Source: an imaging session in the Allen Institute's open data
# A still picture, a moving circuit: inhibitory cells of visual cortex take turns over fifteen seconds

A mouse runs at a steady pace in front of a striped pattern that does not move. For about six seconds after the pattern appears, the inhibitory neurons of its visual cortex seem to be settling down. Then, with nothing new on the screen, nearly a third of them begin to climb, and they reach about three times their earlier activity. A small group scattered among them loses about two thirds of its own. The next change of pattern sends both groups back to the start.

The state they move towards resembles the one they enter when the pattern is taken away altogether. Part of this circuit appears to treat an old picture increasingly like no picture. It does so while the mouse has largely stopped working for reward.

## The circuit and the experiment

Cortical inhibition comes from several families of cells, known from other work. Parvalbumin cells inhibit the cell bodies of excitatory neurons, and somatostatin cells inhibit their dendrites. VIP cells, named for vasoactive intestinal peptide, mainly inhibit somatostatin cells and are inhibited by them in return. Layer 1, at the surface, holds further cells that give slow inhibition to the tips of dendrites.

In this five-month-old male mouse, the calcium indicator jGCaMP8s was targeted to inhibitory neurons of all families. The account covers 564 active cell bodies in primary visual cortex, imaged together for an hour at eight depths from 35 to 325 µm, in a column 400 µm wide. Activity is given as ΔF/F, the fractional rise in a cell's fluorescence above its baseline. That baseline need not be silence, so ratios of activity are rough. The recording does not reveal a cell's family, so every family name attached to a group below is a guess.

The mouse was at an early stage of learning to report visual changes. A stationary grating stayed on the screen and occasionally turned by a right angle, and a lick within a second earned water. Licking too soon postponed the change. There were 320 changes, at least 6.8 seconds apart, and 41 sham changes at which nothing happened. Later training stages flash the picture briefly. This stage leaves it on, which exposes the circuit's slow behaviour.

The mouse also supplied a useful control by losing interest. In 225 intervals between changes it neither licked nor received water. Of these, 39 lasted more than 11 seconds, and they are called long waits here.

## Three groups take turns

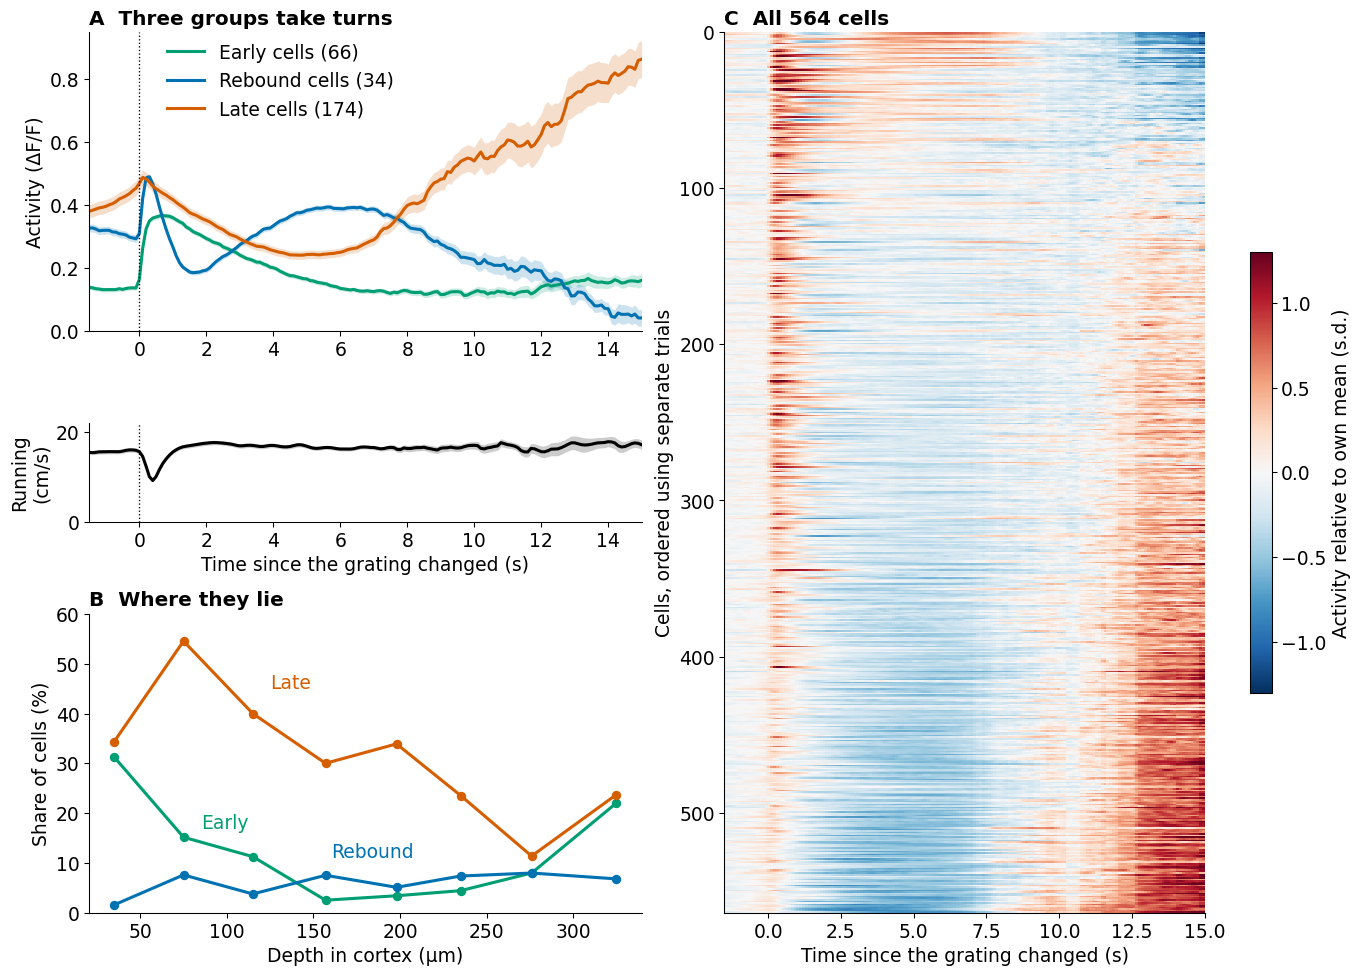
The three groups below are the clearest cases in a continuum of time courses (panel C). Together they hold about half of the cells.

**1. Late cells climb while nothing happens.** During long waits, 361 cells (64%) became reliably more active. In 174 of them (31% of all cells) the rise exceeded 0.25 ΔF/F. These late cells, orange in panel A, averaged 0.23 at four to six seconds after a change and 0.75 towards the end of the wait. They rose in 38 of the 39 waits, and cells picked on half of the waits rose just as much in the other half.

The climb had no fixed starting time. It was clearly under way by 8.8 seconds in half of the intervals, and the middle half of starting times ran from 7.3 to 11.4 seconds. A new grating reversed it. After changes that ended a wait of at least 9.5 seconds, late cells sank from 0.69 to 0.28 within about five seconds. After sham changes they carried on upward, from 0.46 to 0.82.

The mouse was not speeding up: it ran at 17.4 cm/s early in the wait and 16.6 cm/s late. Nor were the cells merely picking up light from the neuropil, the mesh of fibres around them. Their cell bodies brightened by 22% and the neuropil by 8%.

Late cells were commonest near the surface, making up 55% of cells at 75 µm and 11% at 276 µm (panel B). They were also small, about 12.5 µm across against 14 µm for the rest. Position and size suggest that many are VIP cells, probably joined by some layer 1 cells. Their time course suggests release from a suppression imposed by each new grating.

**2. A few rebound cells do the opposite.** Thirty-four cells (6%) followed a course with four parts. They gave a brief burst at the change, dipped at about 1.5 seconds, rebounded to a broad peak at five to seven seconds, and then faded. Over long waits they fell from 0.38 to 0.11, and they declined in 36 of the 39. In 27 of these cells the uncorrected fluorescence dimmed, although the neuropil around the group was brightening.

Rebound cells and late cells opposed each other from moment to moment. In intervals without licking, once the response to the change had passed, the group averages had a correlation of −0.76; over the whole hour it was −0.51. Some of that follows from how the groups were defined. But in those intervals it remained −0.60 after allowing for running and for the average time course under each grating, where chance gave values within about ±0.1. When one group ran above its usual course, the other ran below, although this finer opposition shows only once the shared glow of the neuropil is subtracted.

Rebound cells showed no clear layering, making up 2 to 8% of cells at every depth. They may be somatostatin cells. In other work, somatostatin cells favour strong visual contrast and VIP cells weak contrast, and the two are thought to hold each other in check (Millman and colleagues, 2020). Mutual inhibition would produce this seesaw. So would a common input acting on the two groups with opposite signs, and this recording cannot separate those possibilities.

**3. Early cells prolong the change, at two depths.** Most inhibitory cells answered a change at once. Activity rose in 420 cells (74%), or about 60% on a stricter allowance for the neuropil, which brightened too. The rise began within one imaging frame, about a tenth of a second, and in most cells it was half gone within a second. Late cells barely took part: they rose by 0.03, no more than at sham changes.

Sixty-six early cells (12%) held their response much longer. They rose from 0.13 to about 0.37, peaked at 0.7 seconds and did not fall halfway back until 2.9 seconds. They were unevenly layered: 20 of 64 cells at 35 µm, only 7 of 207 cells between 157 and 235 µm, and 13 of 59 at 325 µm.

The upper set lies in layer 1, whose cells deliver prolonged inhibition to dendrites in auditory cortex (Abs and colleagues, 2018). The lower set lies near the expected top of layer 4, so it may be a different cell type with a similar time course. The rebound cells' dip falls within the period when early cells are active. One guess is that early cells hold rebound cells down, and rebound cells in turn hold late cells down, so that each group's decline releases the next. Slow clearance of calcium could also lengthen the early cells' signal.

## What the climb means

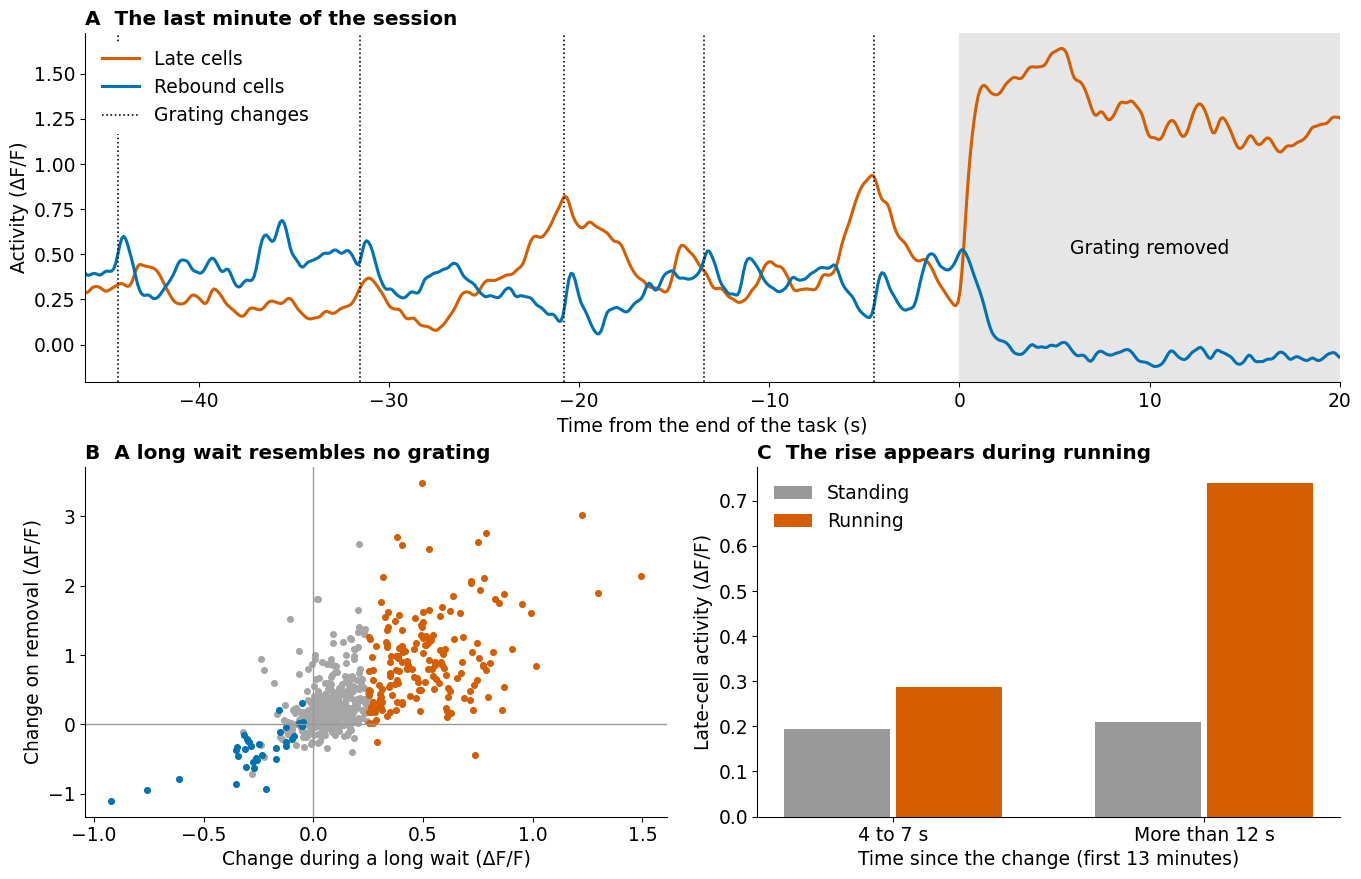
**4. An old grating acts like an absent one, when the mouse runs.** Imaging continued for 20 seconds after the task ended, when the screen presumably went blank, at an unknown brightness. The mouse kept running. Within about a second the late cells leapt up, and they averaged 1.29, against 0.34 over the preceding five minutes (panel A). At their most active during the task, late under one unchanging grating, they had held almost the same level, 1.24, for as long. Of the 174 late cells, 172 rose, while 30 of the 34 rebound cells fell. Across all cells, behaviour during long waits predicted behaviour on removal, with a rank correlation of 0.67 (panel B). This was a single event, but it played no part in defining the groups.

The simplest explanation is adaptation. The visual drive from an unchanging pattern weakens, the rebound cells lose their support, and the late cells escape. Removing the pattern would do the same thing at once. In other mice, somatostatin cells mostly weaken during ten seconds of a high-contrast drifting grating, while VIP and parvalbumin cells strengthen (Heintz and colleagues, 2022).

One rival explanation is expectation. VIP cells in trained mice ramp up before a familiar picture is due, and further if it is omitted (Garrett and colleagues, 2020). Here, too, the climb began about when a change became possible. However, it occurred while the mouse was ignoring rewards. Its timing also depended on the picture, typically 7.5 seconds under one grating and 10 to 11 under the other three, although all followed the same schedule. Ramps on shorter time scales also occur in untrained mice (Huang and colleagues, 2026). The evidence favours adaptation without excluding expectation, or slow shifts of arousal and gaze, which were not measured here.

Elapsed time alone was not enough. In the first 13 minutes the mouse alternated between standing and running. More than 12 seconds after a change, late cells averaged 0.74 during running but only 0.21 during standing. At four to seven seconds the values were 0.29 and 0.19 (panel C). In the 20 seconds before the task, with no grating and little running, they reached only 0.50. These comparisons rest on few episodes, and the standing mouse also licked more. In the handful of intervals that held both running and standing, the gap was smaller, about 0.6 against 0.4. The drive may therefore come from an aroused state that accompanies running and outlasts it, and a fresh grating may block that drive.

## The same stripes, turned upside down

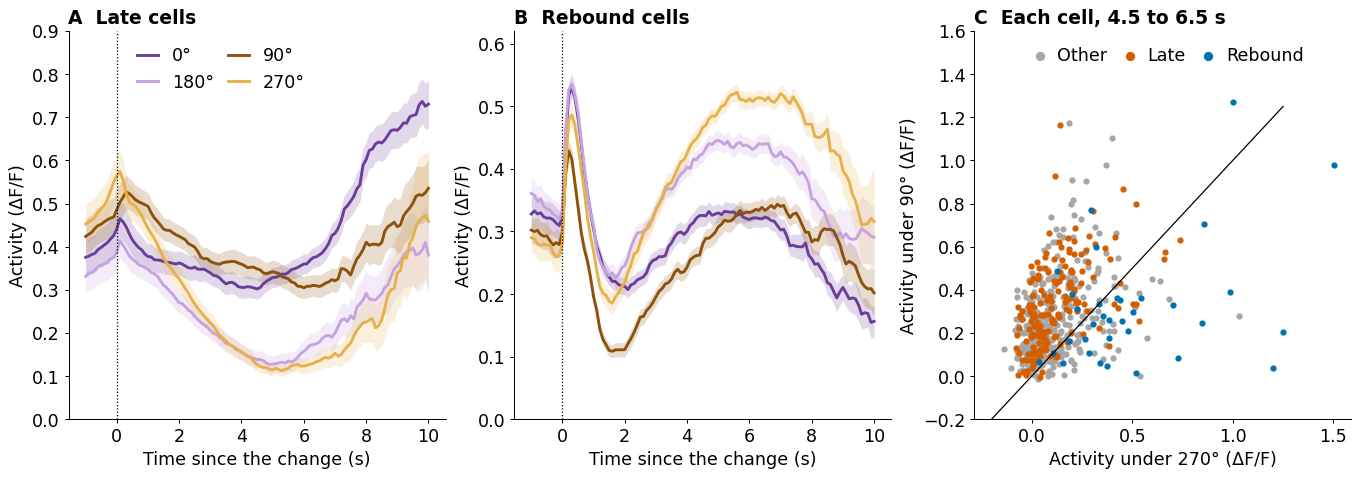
**5. Gratings of the same orientation set very different levels of inhibitory activity.** The four gratings were set at 0°, 90°, 180° and 270°. A half turn leaves the orientation of stationary stripes unchanged, so the cells might have been expected to see only two pictures.

They distinguished all four. At 4.5 to 6.5 seconds after a change, 402 cells were reliably more active under 90° than under 270°, and only 63 showed the reverse (panel C). Likewise 395 favoured 0° over 180°, against 34. Average ΔF/F across the population was about twice as high under the favoured member of each pair: 0.28 against 0.14, and 0.23 against 0.13. Differences within the pairs made up 74% of the variation among the four gratings, and orientation only 26%.

The seesaw appeared again. Late cells were suppressed most deeply by 180° and 270°, the two gratings that drove rebound cells best (panels A and B). The population pattern identified the grating on 90% of held-out trials, with chance near 25%, and it separated 90° from 270° without error. Running speed managed only 32%. At 12 to 14 seconds the same pattern still gave the orientation of the stripes in 22 of 23 waits, so the climb does not erase the picture. But all six waits under 180° now resembled 0°, its less suppressive partner.

The probable cause of the differences within pairs is the position of the stripes. A half turn can exchange light and dark bars, and the bars in the published protocol are broad, about 12 degrees of visual angle. This small patch of cortex may therefore face mostly a light bar under one grating and a dark bar under its partner. In support, the neuropil's preference for 90° over 270° weakened smoothly from one side of the imaged area to the other, as a map of visual space would predict, though the other pair showed a much weaker gradient. Stripe positions and gaze were not available, so this remains an inference.

## What the mouse did with the change

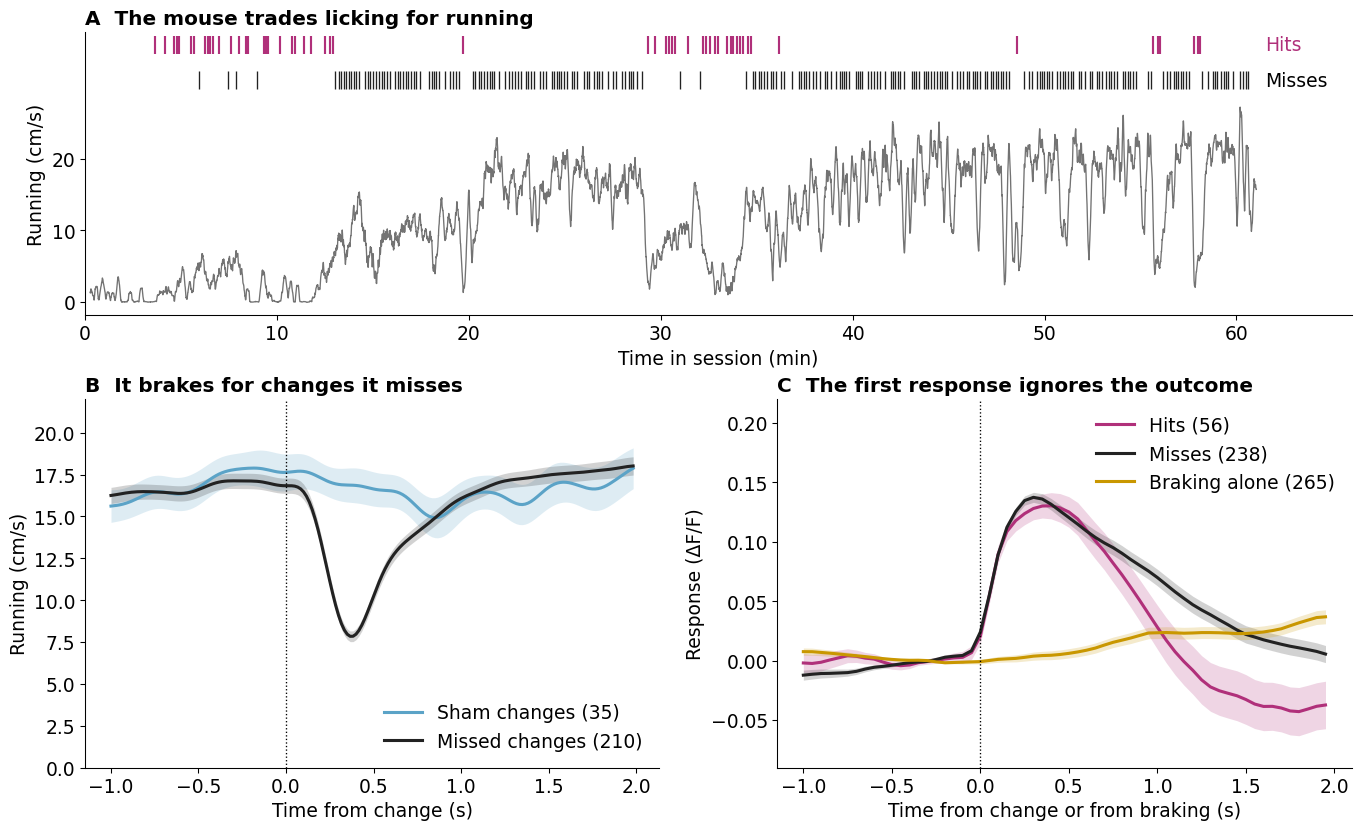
**6. Missed changes reached both the cortex and the legs.** The mouse worked in two spells, the first 13 minutes and about minutes 29 to 35. In these it answered 47 of 54 changes, though with many premature licks. Outside them it answered 9 of 240 and ran almost continuously (panel A). Changes that brought free water are left out of these counts.

Yet it kept reacting. On missed changes during running, it began to brake after about 0.15 seconds, slowed from 17 to 8 cm/s by 0.4 seconds, and was back near full speed at about one second (panel B). It lost more than a quarter of its speed on 73% of 210 such misses, compared with 29% of 35 sham changes. It was still braking at the end of the hour.

The first cortical response was the same size whatever the outcome. The responsive cells rose by 0.12 on hits and 0.12 on misses (panel C), and cell-by-cell responses correlated at 0.89 between the two. Braking did not cause this response: 265 spontaneous slowdowns of similar depth came with a rise of only 0.005. Many missed changes had therefore been registered well enough to alter the mouse's stride. The brake may be an orienting reflex or the remnant of a learned approach to the spout. The decision to lick was probably lost further along the pathway.

Single cells hardly told hits from misses in the first 0.4 seconds. About 130 did so by 0.7 seconds, when licking had usually begun, and about 200 after the first second. But the mouse slowed or stopped to drink, and the later differences largely vanished once running was allowed for. VIP cells are known to respond to reward across the cortex (Szadai and colleagues, 2022). This session could not separate such a signal from movement.

**7. A lick from standstill brightens the whole field.** The mouse began 189 bouts of licking well away from any change. When it licked from a standstill (91 bouts), 512 cells brightened, by an average of 0.12 across the population, comparable to the response to a new grating. The neuropil brightened as much as the cell bodies, so not all of these cells need have fired. On average the rise began about 0.2 seconds before the tongue touched the spout, which could pass for a preparatory signal.

However, it kept time with the body. In about a quarter of the bouts the wheel stirred early, and the rise came early too, about 0.4 seconds before contact. In the rest, the rise began only about a tenth of a second before contact and the wheel typically moved at about the moment of contact, so neither clearly led. When the mouse licked while running (74 bouts), it braked from about 7 to 2 cm/s. There was then only a small rise of about 0.03 before contact, and almost no cell rose afterwards. The signal looks like a diffuse accompaniment of starting to move, one that may already be present in a running animal. Arousal-related input is a likely source, though movement of the tissue may contribute.

## Cells that seem to ignore the screen

**8. Cells that ignore the change can still depend on the picture.** Ninety-five cells gave no reliable immediate response to a change, and a brief test would have called them non-visual. Yet 59 of them were late cells, whose activity depended strongly on how long the grating had been there.

Two other striking cases lay in layer 1, at 35 µm. They averaged just 0.03 and 0.08 through the hour of gratings and responded to changes by 0.02 or less. When the grating was withdrawn, they rose to 1.8 and 1.9. Both were also active before the task began, at 0.65 and 2.0. Apart from occasional bursts, which were large in one of them, they appear to be held down by the grating, with almost none of the escape that late cells achieve. For these two, an old picture is nothing like no picture. The source of the suppression is unknown, but in auditory cortex somatostatin cells control the sensory responses of layer 1 cells (Abs and colleagues, 2018).

At the other extreme, one rebound cell at 276 µm answered changes with a jump of 0.9, nearly ten times the typical response, and was also among the steepest to fade.

## What this adds up to

In this one mouse, a stationary picture produced no steady level of inhibitory activity. Which cells were active depended on the picture's age, probably on where its stripes fell, and on running or the arousal that goes with it. Whether the mouse went on to lick made no measurable difference to the average size of the first response.

If the family guesses are right, inhibition of excitatory dendrites by some somatostatin cells swells to a second peak about six seconds into a new scene and then gives way as VIP cells take over. That might restore sensitivity to a scene that is fading through adaptation. No such benefit showed here: the average immediate response to a change was no larger after long waits than after short ones (0.11 against 0.12), and braking was no stronger. Excitatory cells were not recorded, so what the handover does to them remains open.

